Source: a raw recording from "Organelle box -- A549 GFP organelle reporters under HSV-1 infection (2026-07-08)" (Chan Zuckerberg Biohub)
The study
Live A549 human lung adenocarcinoma cells, each well carrying one GFP-tagged organelle marker, are left uninfected or infected with mCherry-tagged herpes simplex virus 1 (HSV-1) at MOI 3 and imaged on a spinning-disk confocal.

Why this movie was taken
It is one of 32 infected fields (wells B2, C2) with the TOMM20 marker; 18 uninfected fields (wells A2, D2) are controls. This field is from infected well C2. Top left: GFP-TOMM20, mitochondrial outer membrane, a maximum projection that may not span the cells' whole depth. Top right: label-free phase, reconstructed from brightfield, one plane. Bottom left: the virus's mCherry, which fills infected cells, one plane. Bottom right: Hoechst (DNA), one plane. Seven frames, at 0, 3, 6, 9, 12, 15 and 18 h after virus was added; 0.351 µm per pixel. Cells can move, divide or detach unseen between frames. Fluorescence is shown at gamma 0.7 with fixed contrast; the brightest parts can saturate. Bleaching, drift and focus are not corrected. Fields of one well may overlap and are not independent replicates. Nobody chose this field for what it shows.

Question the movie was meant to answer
What, if anything, changes in the mitochondria, cell shape, nuclei and viral mCherry signal over 18 h after virus is added, and when?

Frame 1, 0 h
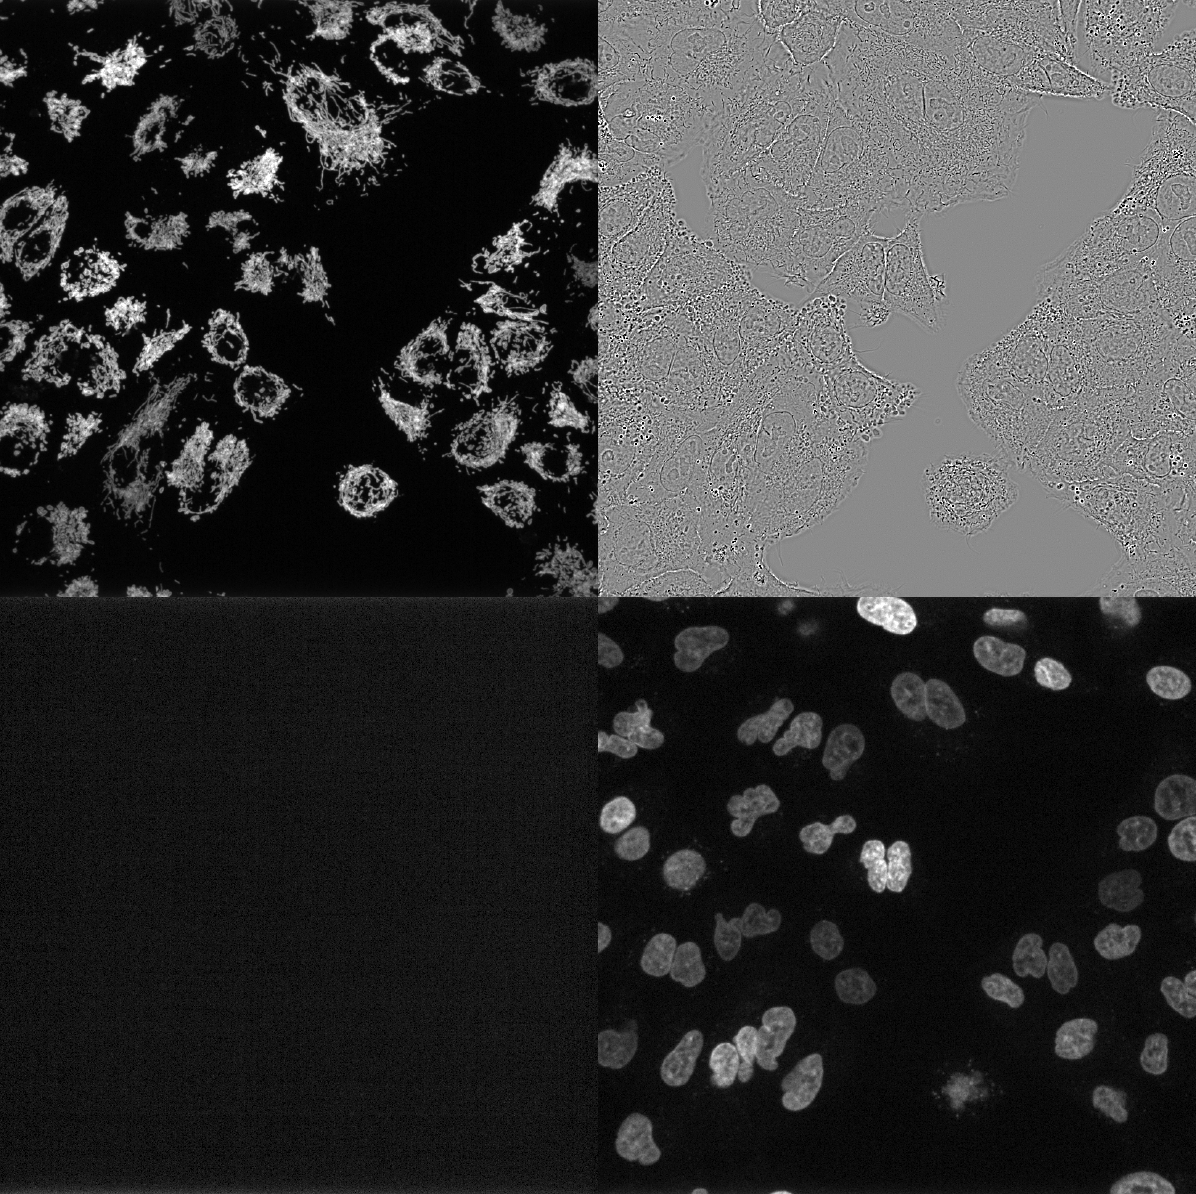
These A549 cells are an adherent epithelial sheet whose mitochondria are normally carried along microtubules and reshaped by fusion and fission. GFP-TOMM20, a receptor of the outer-membrane protein import complex, maps where those mitochondria lie, but not how well they respire. HSV-1 fuses with the cell, sends its capsid along microtubules to the nuclear pores, and there transcribes and replicates its DNA. In other work, the resulting replication compartments push host chromatin aside, host protein synthesis falls, and mitochondria are often redistributed. The experiment asks whether and when such changes accompany viral gene expression, which mCherry reports.

At 0 h the cells show no sign of infection. mCherry is at background, as expected before viral genes are expressed, so this cannot tell us which cells have taken up virus. Most cells are flat and spread in islands around cell-free gaps. Their mitochondria surround the nuclei, but vary from long filaments reaching outward to compact clumps, a baseline diversity that later clustering must exceed. Nuclei have textured chromatin, and many are already lobed or notched, so irregular shape alone will not indicate infection. One isolated, compact, granular cell has diffuse, patchy Hoechst signal; it may be mitotic, unhealthy, or have its nucleus outside the imaged plane.

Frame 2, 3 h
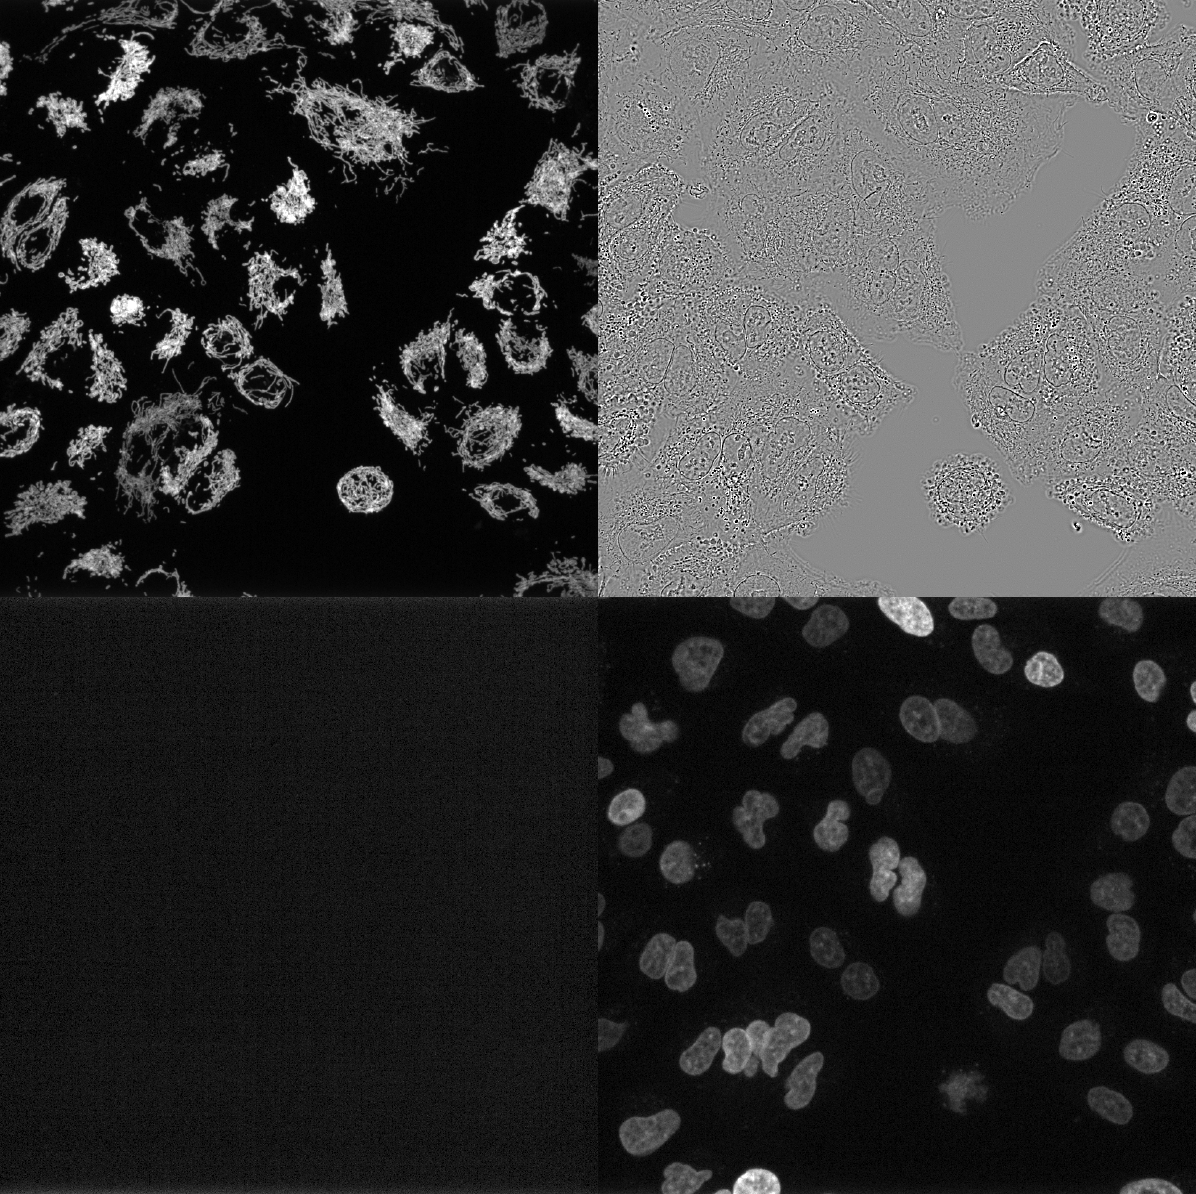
The cells are spreading and moving, and many mitochondrial networks now look longer and smoother. Blebbed cells bordering the gap have flattened, and the sheet advances into it behind thin, broad margins, probably through actin-driven protrusion and new adhesions. Uninfected sheets spread over the same interval too, so the spreading needs no infection and may be ordinary growth or recovery from handling.

Short rods and beads in several cells have given way to curved filaments around the nuclei, consistent with fusion outpacing fission or with mitochondria being drawn out along microtubules. Uninfected fields show no consistent lengthening by 3 h, whereas other infected fields do, which favours an early response to virus, although an effect of adding the inoculum is not excluded. One cell goes the other way, its mitochondria gathering into a dense clump.

mCherry remains at background, so reporter expression is not yet detectable, though entry and early transcription could be under way. Nuclei keep their varied, lobed shapes without clear chromatin displacement. The isolated compact cell persists with mesh-like mitochondria and diffuse Hoechst, making ordinary mitosis less likely.

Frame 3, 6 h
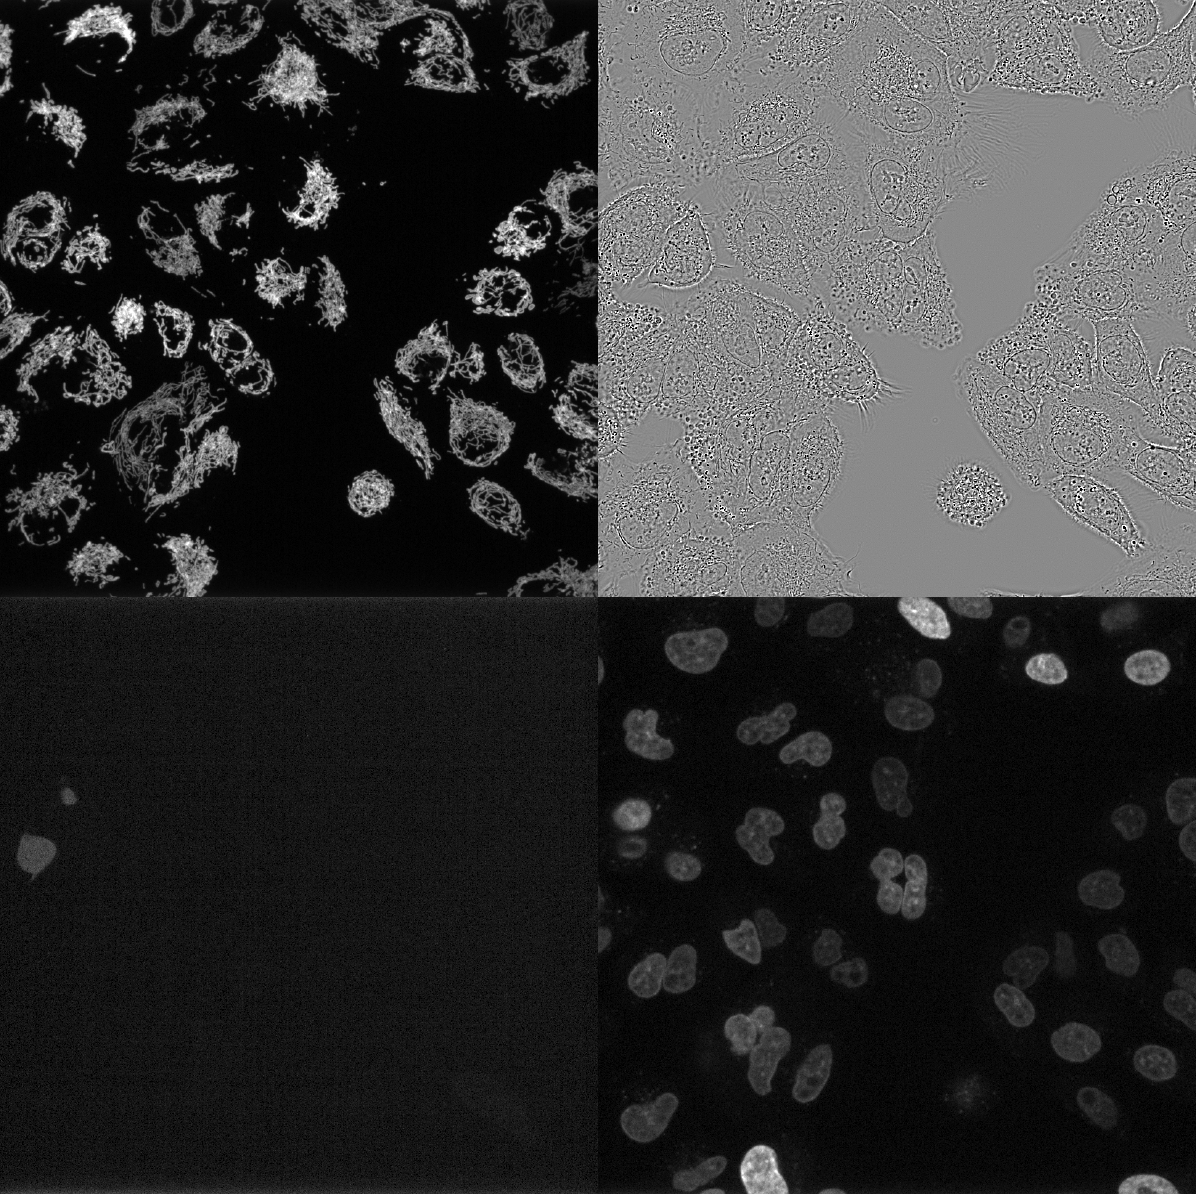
The first cells now make detectable viral mCherry. One cell body fills with it, a smaller patch nearby also lights up, perhaps the far tip of the same cell or a fragment, and an elongated cell across the gap is just above background. Viral gene expression is therefore under way by 6 h, having begun earlier because mCherry must accumulate and mature. The brightest cell appears to contain a small, dim nucleus with Hoechst concentrated at its rim, consistent with replication compartments displacing chromatin. A few mCherry-negative nuclei also look hollow, possibly because they are infected but below detection, or because one focal plane cuts them differently.

The broad margins seen at 3 h have partly reversed: cells pull back from the gap, leaving fine retraction fibres still anchored to the substrate. Uninfected sheets keep advancing at this time, so the retraction is probably an effect of infection even though most contracting cells still lack mCherry. Mitochondria in many cells gather into curved, mostly filamentous cages around nuclei, without general fragmentation. In other infected cells, mitochondria likewise lengthen and move toward the nucleus by 8-12 h [PMC11045090]. The dense clump has only partly loosened.

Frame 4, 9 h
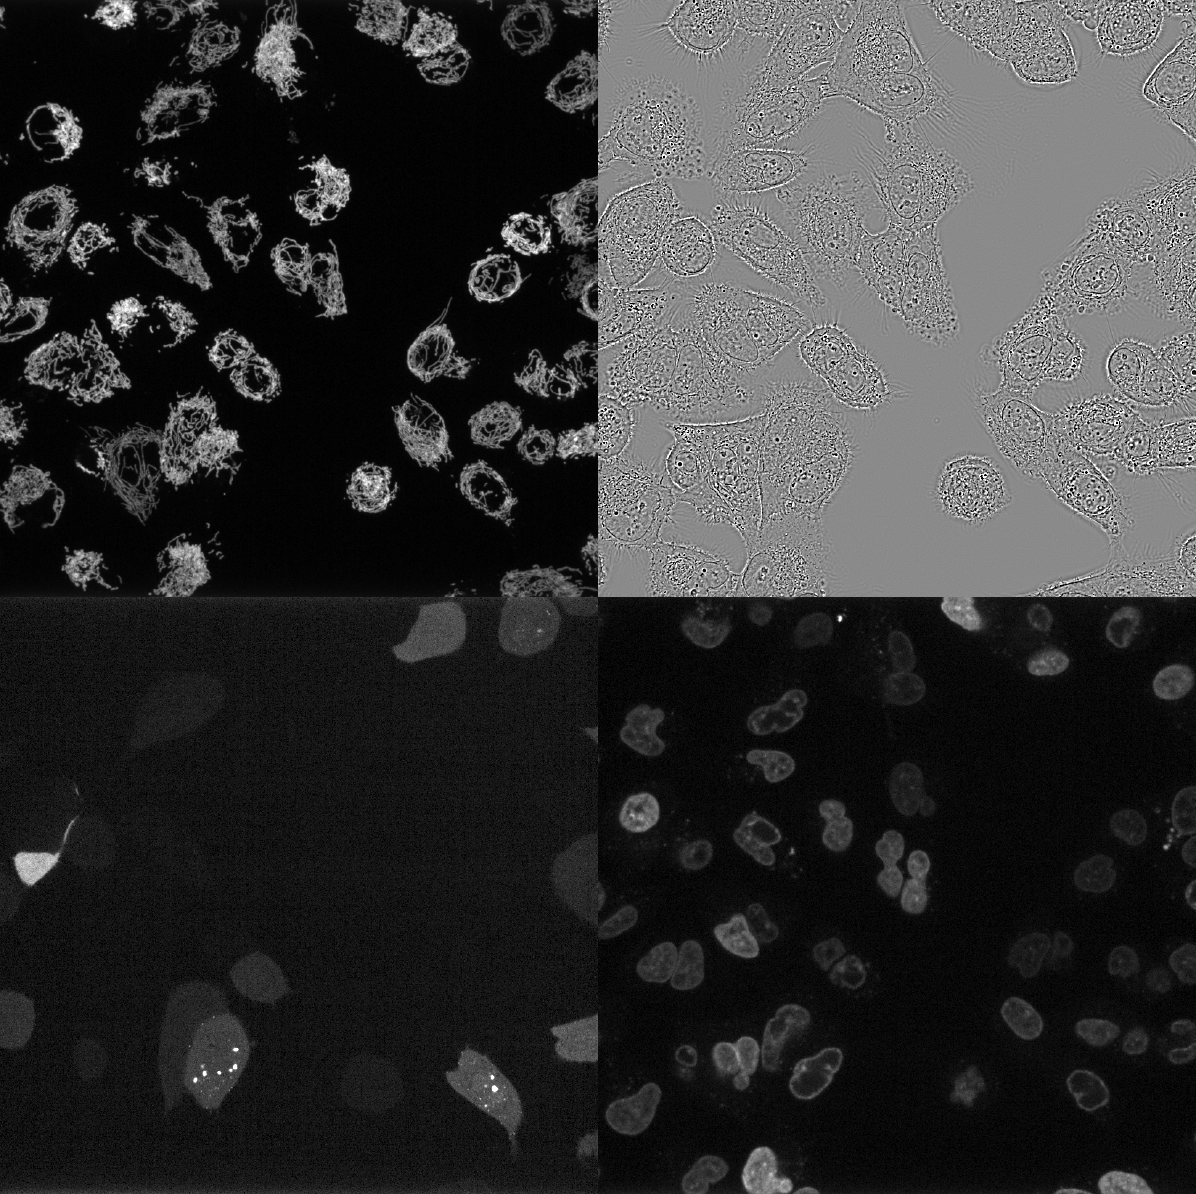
Viral gene expression becomes widespread: more than a dozen cells now make mCherry, at levels from barely detectable to strong, so infection advances at different rates from cell to cell. Chromatin is being driven to the nuclear rim as replication compartments probably expand; several positive cells have hollow, ringed nuclei. One nucleus already hollow at 6 h without mCherry now lies in a positive cell, supporting infection below detection then. Two positive cells with ringed nuclei also carry bright mCherry spots over those nuclei, perhaps viral protein concentrating at assembly sites if mCherry is fused to a structural protein, though aggregates are possible.

Contraction continues, with cells narrowing, leaving retraction fibres and opening gaps. Their mitochondria draw into tighter perinuclear cages, still largely filamentous, so redistribution rather than general fragmentation dominates. The earliest positive cell brightens, shrinks and trails a thin process; its nucleus is no longer clear. The isolated compact cell now shows faint mCherry, so it is probably still synthesising protein.

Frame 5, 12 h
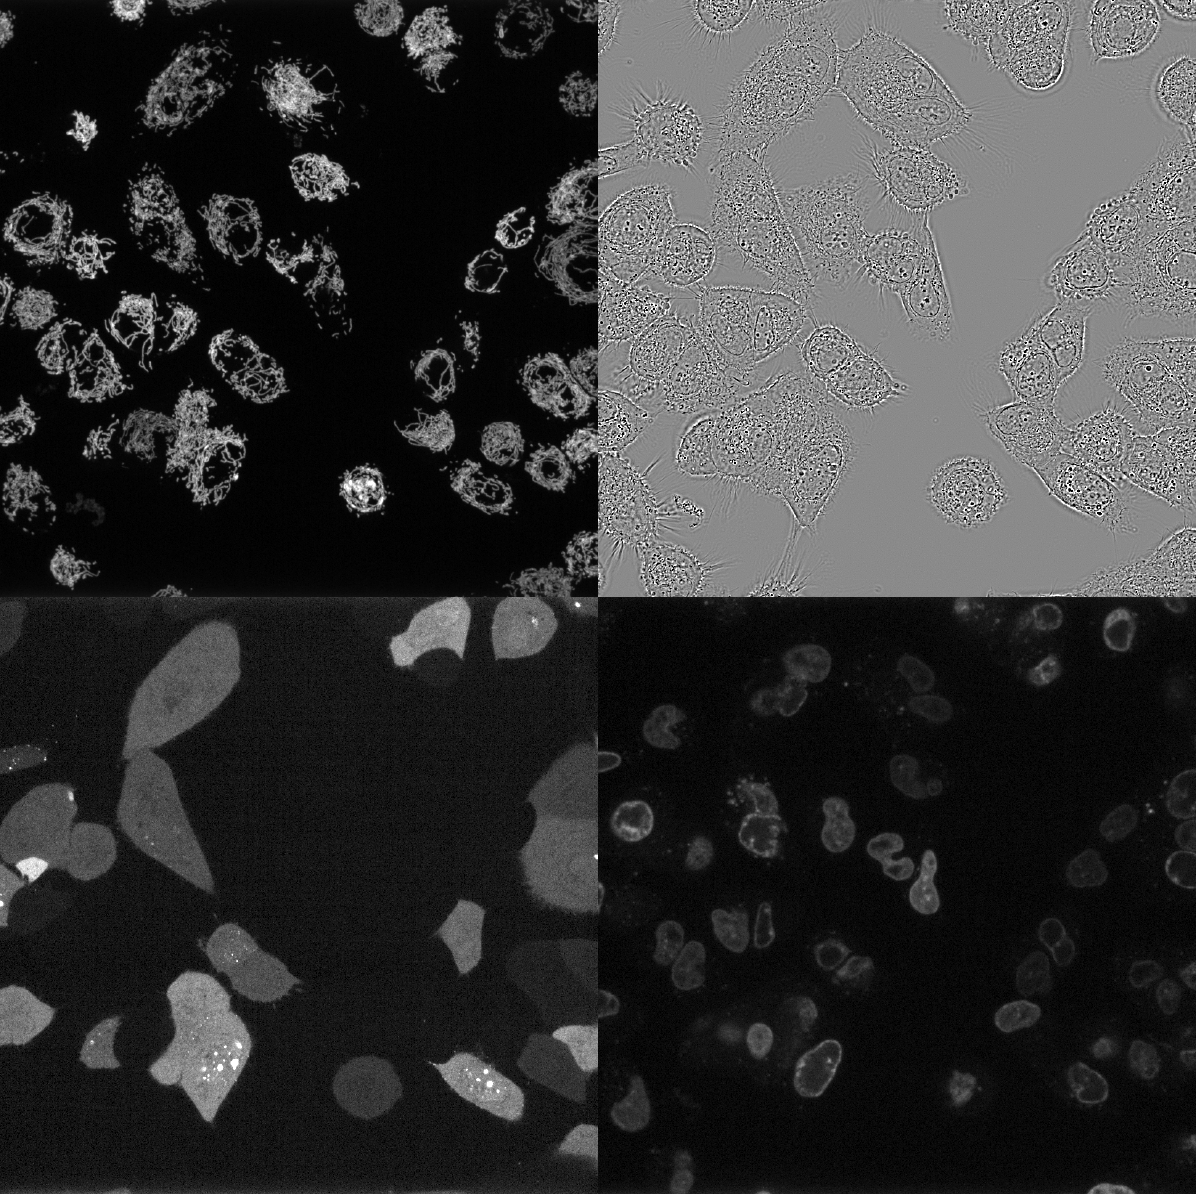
Infection now appears to join cells. Twice, two neighbours that were separate at 9 h, one faintly positive with a rimmed nucleus and the other without detectable mCherry, are replaced by a single body with even mCherry, two nuclei and one mitochondrial network. Membrane fusion by viral glycoproteins best explains this, though the merging was unseen and overlap is not fully excluded. One of these bodies holds a textured nucleus beside a rimmed one, as expected if a less advanced cell was drawn in.

Elsewhere viral gene expression strengthens: most earlier positive cells brighten and many new ones cross detection, though several beside the gap remain at background. Unequal starting infections could explain this, with later spread possible. One nucleus becomes rimmed in a cell still without mCherry, so chromatin displacement and reporter do not always go together. In the two spotted cells, mCherry spots multiply, suggesting ongoing viral protein accumulation or aggregation.

Mitochondria begin to break up. The lower joined body, next to the binucleate one above it, has lost its long filaments and holds short rods and beads; some mCherry-negative cells also carry shorter pieces, while others keep filamentous cages, so fission is not yet tied to reporter level. One negative cell contracts onto spiky retraction fibres as its mitochondria clump. The earliest positive cell shrinks to a bright remnant, probably dying.

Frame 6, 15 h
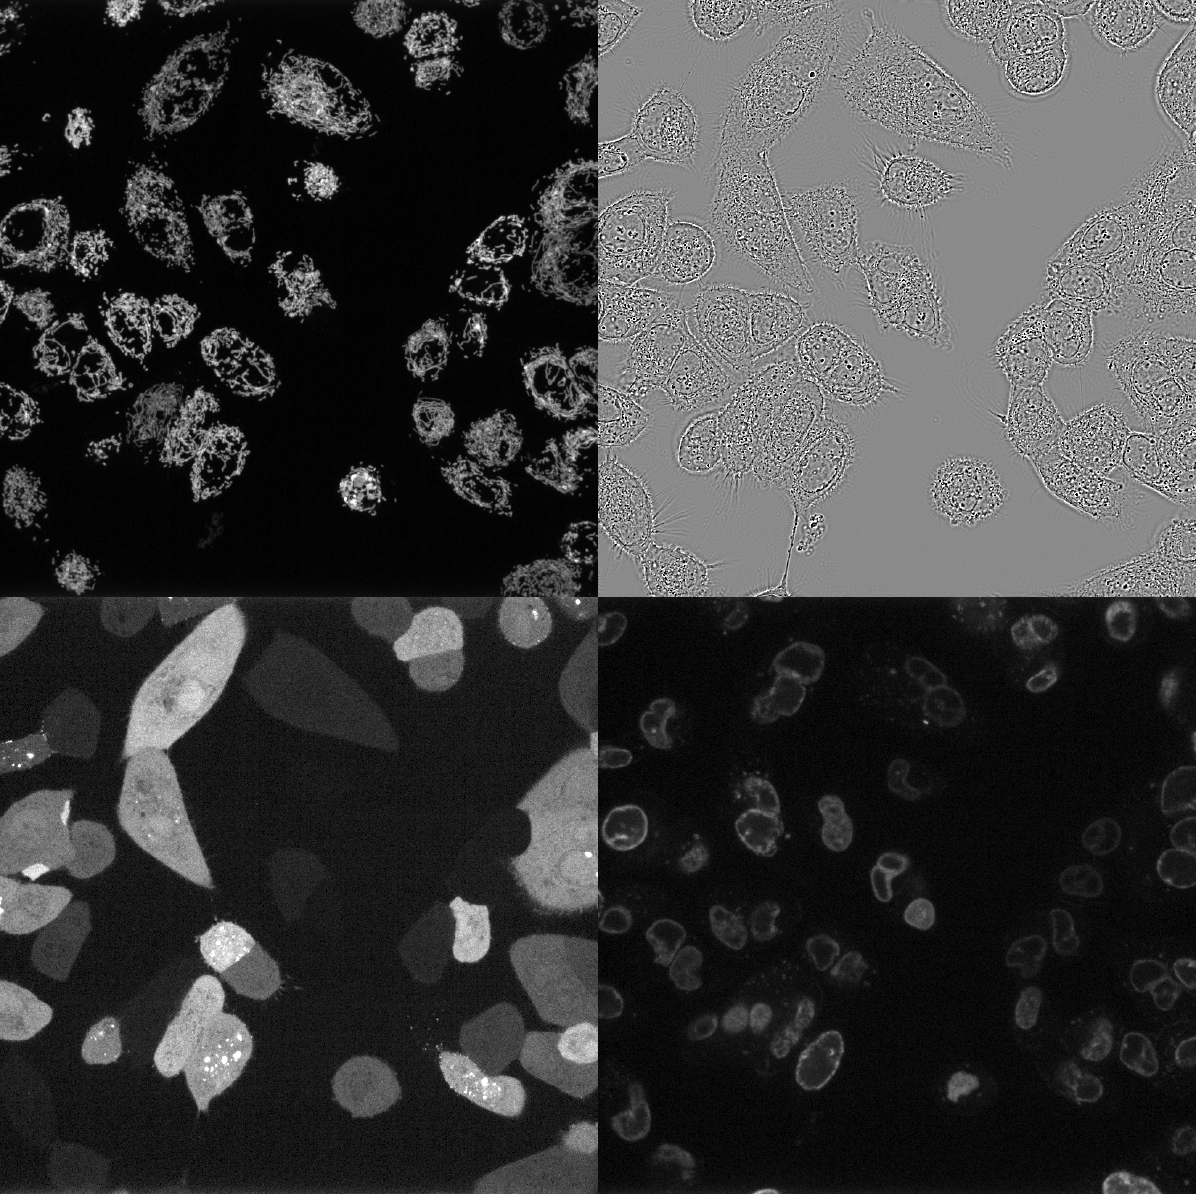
Viral gene expression deepens and reaches most of the sheet: earlier positive cells brighten strongly, and several cells beside the gap now cross detection. Late starters or secondary infection could both explain these. In several large positive cells mCherry now stands brighter over the nucleus than the cytoplasm, consistent with viral protein accumulating there. Puncta multiply in spotted cells, and small ones now lie beyond the border of one, over the adjoining cell that lacks mCherry of its own. They could be released virus taken up or attached there, or membrane fragments. Touching neighbours often keep very different mCherry levels, so most cells have not fused. More nuclei appear hollow and rimmed, now about two thirds of those measured, supporting continued chromatin displacement.

Mitochondrial shortening now goes with viral gene expression: networks in mCherry-positive cells have about a quarter more free ends for their length than those in cells still at background, consistent with fission outpacing fusion. Shape still matters. One newly, faintly positive cell elongates, its clumped network spreading throughout it, while a nearby mCherry-negative cell contracts further onto retraction fibres, packing its mitochondria tightly. The isolated compact cell gains mCherry while its Hoechst signal becomes more compact, possibly chromatin condensation.

